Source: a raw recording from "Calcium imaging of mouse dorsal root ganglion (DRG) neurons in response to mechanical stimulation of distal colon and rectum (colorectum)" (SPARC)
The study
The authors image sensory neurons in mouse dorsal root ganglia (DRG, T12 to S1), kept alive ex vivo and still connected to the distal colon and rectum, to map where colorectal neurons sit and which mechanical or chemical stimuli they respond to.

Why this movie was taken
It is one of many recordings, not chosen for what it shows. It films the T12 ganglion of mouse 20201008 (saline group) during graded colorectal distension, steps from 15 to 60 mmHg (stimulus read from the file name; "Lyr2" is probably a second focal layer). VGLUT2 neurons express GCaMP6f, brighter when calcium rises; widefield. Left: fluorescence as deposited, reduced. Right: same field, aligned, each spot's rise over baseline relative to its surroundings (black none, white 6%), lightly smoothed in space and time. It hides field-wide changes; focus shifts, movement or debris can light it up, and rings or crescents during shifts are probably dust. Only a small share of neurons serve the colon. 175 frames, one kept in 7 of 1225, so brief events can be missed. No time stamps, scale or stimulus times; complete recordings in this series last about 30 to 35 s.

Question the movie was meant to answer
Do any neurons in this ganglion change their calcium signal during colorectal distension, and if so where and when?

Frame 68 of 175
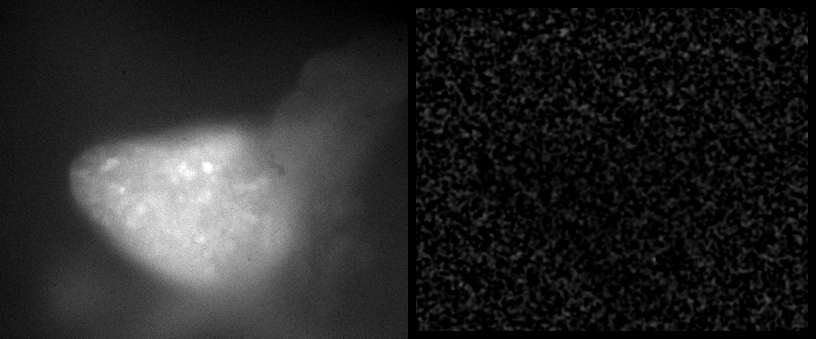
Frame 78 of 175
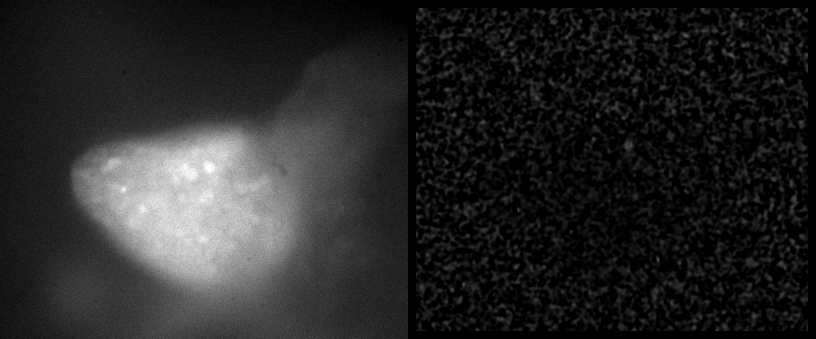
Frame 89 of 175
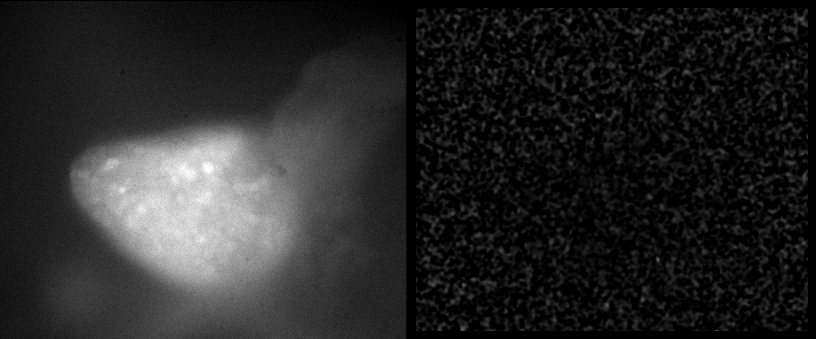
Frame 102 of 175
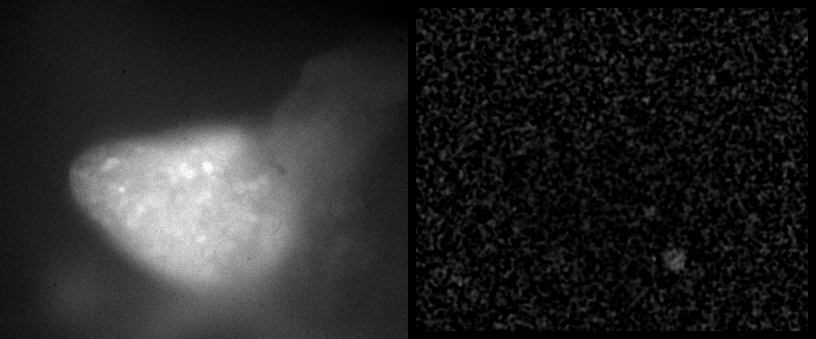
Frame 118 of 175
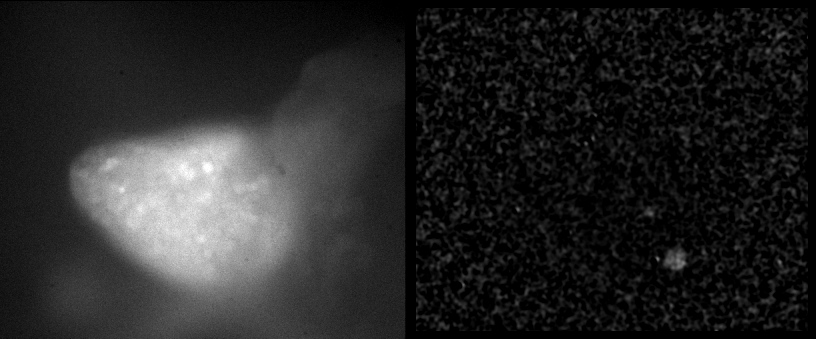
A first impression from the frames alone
State changes in three separate neurons fall near shared, roughly even times (about frames 54, 86, 117 and 153). By the earlier notes, the upper neuron first rises near 54. It falls just as the lower neuron starts, near 86-87. It restarts near 117-119, when the deep neuron gives its last event, and begins its final fall near 153. The gaps are about 32, 31 and 36 frames, or 5 to 7 s if the recording has the usual length. That is similar to pressure steps of a few seconds, so a common external clock such as stepped distension could drive cells that otherwise behave differently. The pattern was picked after the fact, and the lower neuron only becomes clear near 95-100.

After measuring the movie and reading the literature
No shared clock shown in three ganglion neurons
Three sensory neurons in this mouse ganglion do brighten and dim, but only two of the four proposed times involve more than one of them, none involves all three, and the pattern does not return in a second recording, so the even spacing is most likely coincidence.

Sensory neurons that serve the colon should change their calcium signal when the gut is stretched. The first reader saw three T12 neurons changing near frames 54, 86, 117 and 153 and suggested stepped pressure as a common clock. No pressure log, full-rate data or undistended control is available, so that cannot be tested directly.

The single changes are mostly there. Blind change points on the left panel put the upper cell at 57, 88, 114, 118, 128, 136, 156 and 163, the lower at 87, 96, 100 and 105, and the sparse cell at 12, 62 and 120. Only 2 of the 4 proposed times involve two cells, and none involves three. The upper cell's largest change, at 128, was left out. The coincidence at 87/88 is not movement: it survives position matching and none of 60 background patches changes then.

The ganglion is displaced at about 8-32, 41-65, 74-98 and 106-130. Four pushes about 33 frames apart fit the paper's four 5-s steps, and Lyr1 shows the same clock. A regular stimulus is therefore likely.

Locking to it was not found. The 15 events are no nearer step edges than shifted ones (p=0.50), have no common phase (p=0.38) and are not aligned between cells (p=0.29). Seven of 15 lie near the listed times (p=0.002), but those times came from the same traces; in Lyr1 it is 2 of 9 (p=0.45). Four evenly spaced times can be found in 78% of shuffles. The method does find locking in an L6 movie, though only just (p=0.014 or 0.051), and its rise-after-onset test failed.

Lyr1 appears to be a separate trial. There the lower cell rises from 50 and the sparse cell gives no change point; nothing falls near 54, 117 or 153. The upper cell partly repeats, at 59 and 88.

Some results speak against pure coincidence. In Lyr1 the cells' events are closer than chance (p=0.034), with upper and lower changing together at 58/59 and 72. Pooled over both movies, the three coincidences give p from 0.004 to 0.51 depending on settings, and continuous correlations are not significant. An irregular input shared by these two cells stays open.

In the passages read, the source paper and its 2019 predecessor describe step-defined classes, not shared off-edge timing. I judge the even clock a post hoc pattern. What is seen is three cells in one movie; cause and mechanism are untested.

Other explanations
1. Stepped pressure driving the cells with a fixed lag (about 10%). For: spacing resembles the step period; upper 57/59 and 88/88. Against: phase p=0.38 main, 0.93 Lyr1; 153-156 has no step; lower cell starts about 30 frames apart in the two trials.
2. Upper and lower cells share some input without a regular clock (about 12%). For: coincidences at 87/88, 58/59 and 72, at which few background patches change (0, 2 and 1 of 60). Against: 1 coincidence in the main movie (p=0.43 at 1 frame); pooled p runs from 0.004 to 0.51 with settings; continuous correlations not significant (Lyr1 0.069 signed, main 0.82).
3. Movement or focus artefact making shared times (about 5%). For: jumps of 1.3-1.7 px in frames 74-98, one at frame 88, one at 74 in Lyr1. Against: leakage correlation 0.13-0.21; change persists in position-matched frames; 60 background patches per movie show no excess at 87.
4. Direct coupling, one off as another goes on (about 3%). Against: opposite sign only at 87/88; in Lyr1 both rise together.
A separate question is whether the upper cell alone is distension-driven (about 20%; compatible with the main explanation). Against: silent at step 4 in Lyr1, largest near its end in Lyr2.

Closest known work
PMC7991386 (opened, passages) is the nearest: same preparation, T12-S1, same 5-s steps, step-defined classes and tissue motion. It does not, in the passages read, describe evenly spaced changes shared by cells off the step edges. Nothing established here is left as new beyond it.
PMC6513768 (opened, passages around search words): same group and steps, L5-S1 only; no shared clock in those passages.
PMC11017743 (search abstract only): spontaneous DRG calcium activity in vivo under inflammation; differs in tissue and model.
PMC12140901 (search abstract only): adjacent DRG neurons firing together after nerve injury, linked to vessel motion; these cells are far apart.
PMC3791392 (search abstract only): stretch-activated endings in mouse colon; not DRG somata.

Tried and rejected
Cross-correlation registration was contaminated by stationary dust, so dust-masked gradient registration was used. A first registration call failed. Lyr1 and Lyr2 as two cameras on one run: rejected because background dust sits at lag 0,0 while the ganglion is offset, and jitter in steps 3-4 differs; separate trials is an inference. Right-panel change points were too many to use. The 'rise within 8 frames of onset' test failed in the positive control (p=0.11). L2's largest movement was a single displacement from about 23 to 110, so it gave no second clock. The right panel's smoothing and scaling did not produce the changes, which appear in the unsmoothed left panel. Keeping one frame in 7 could hide or shift brief events, mainly in the sparse cell, and limits timing to about 1 frame; this was not testable.

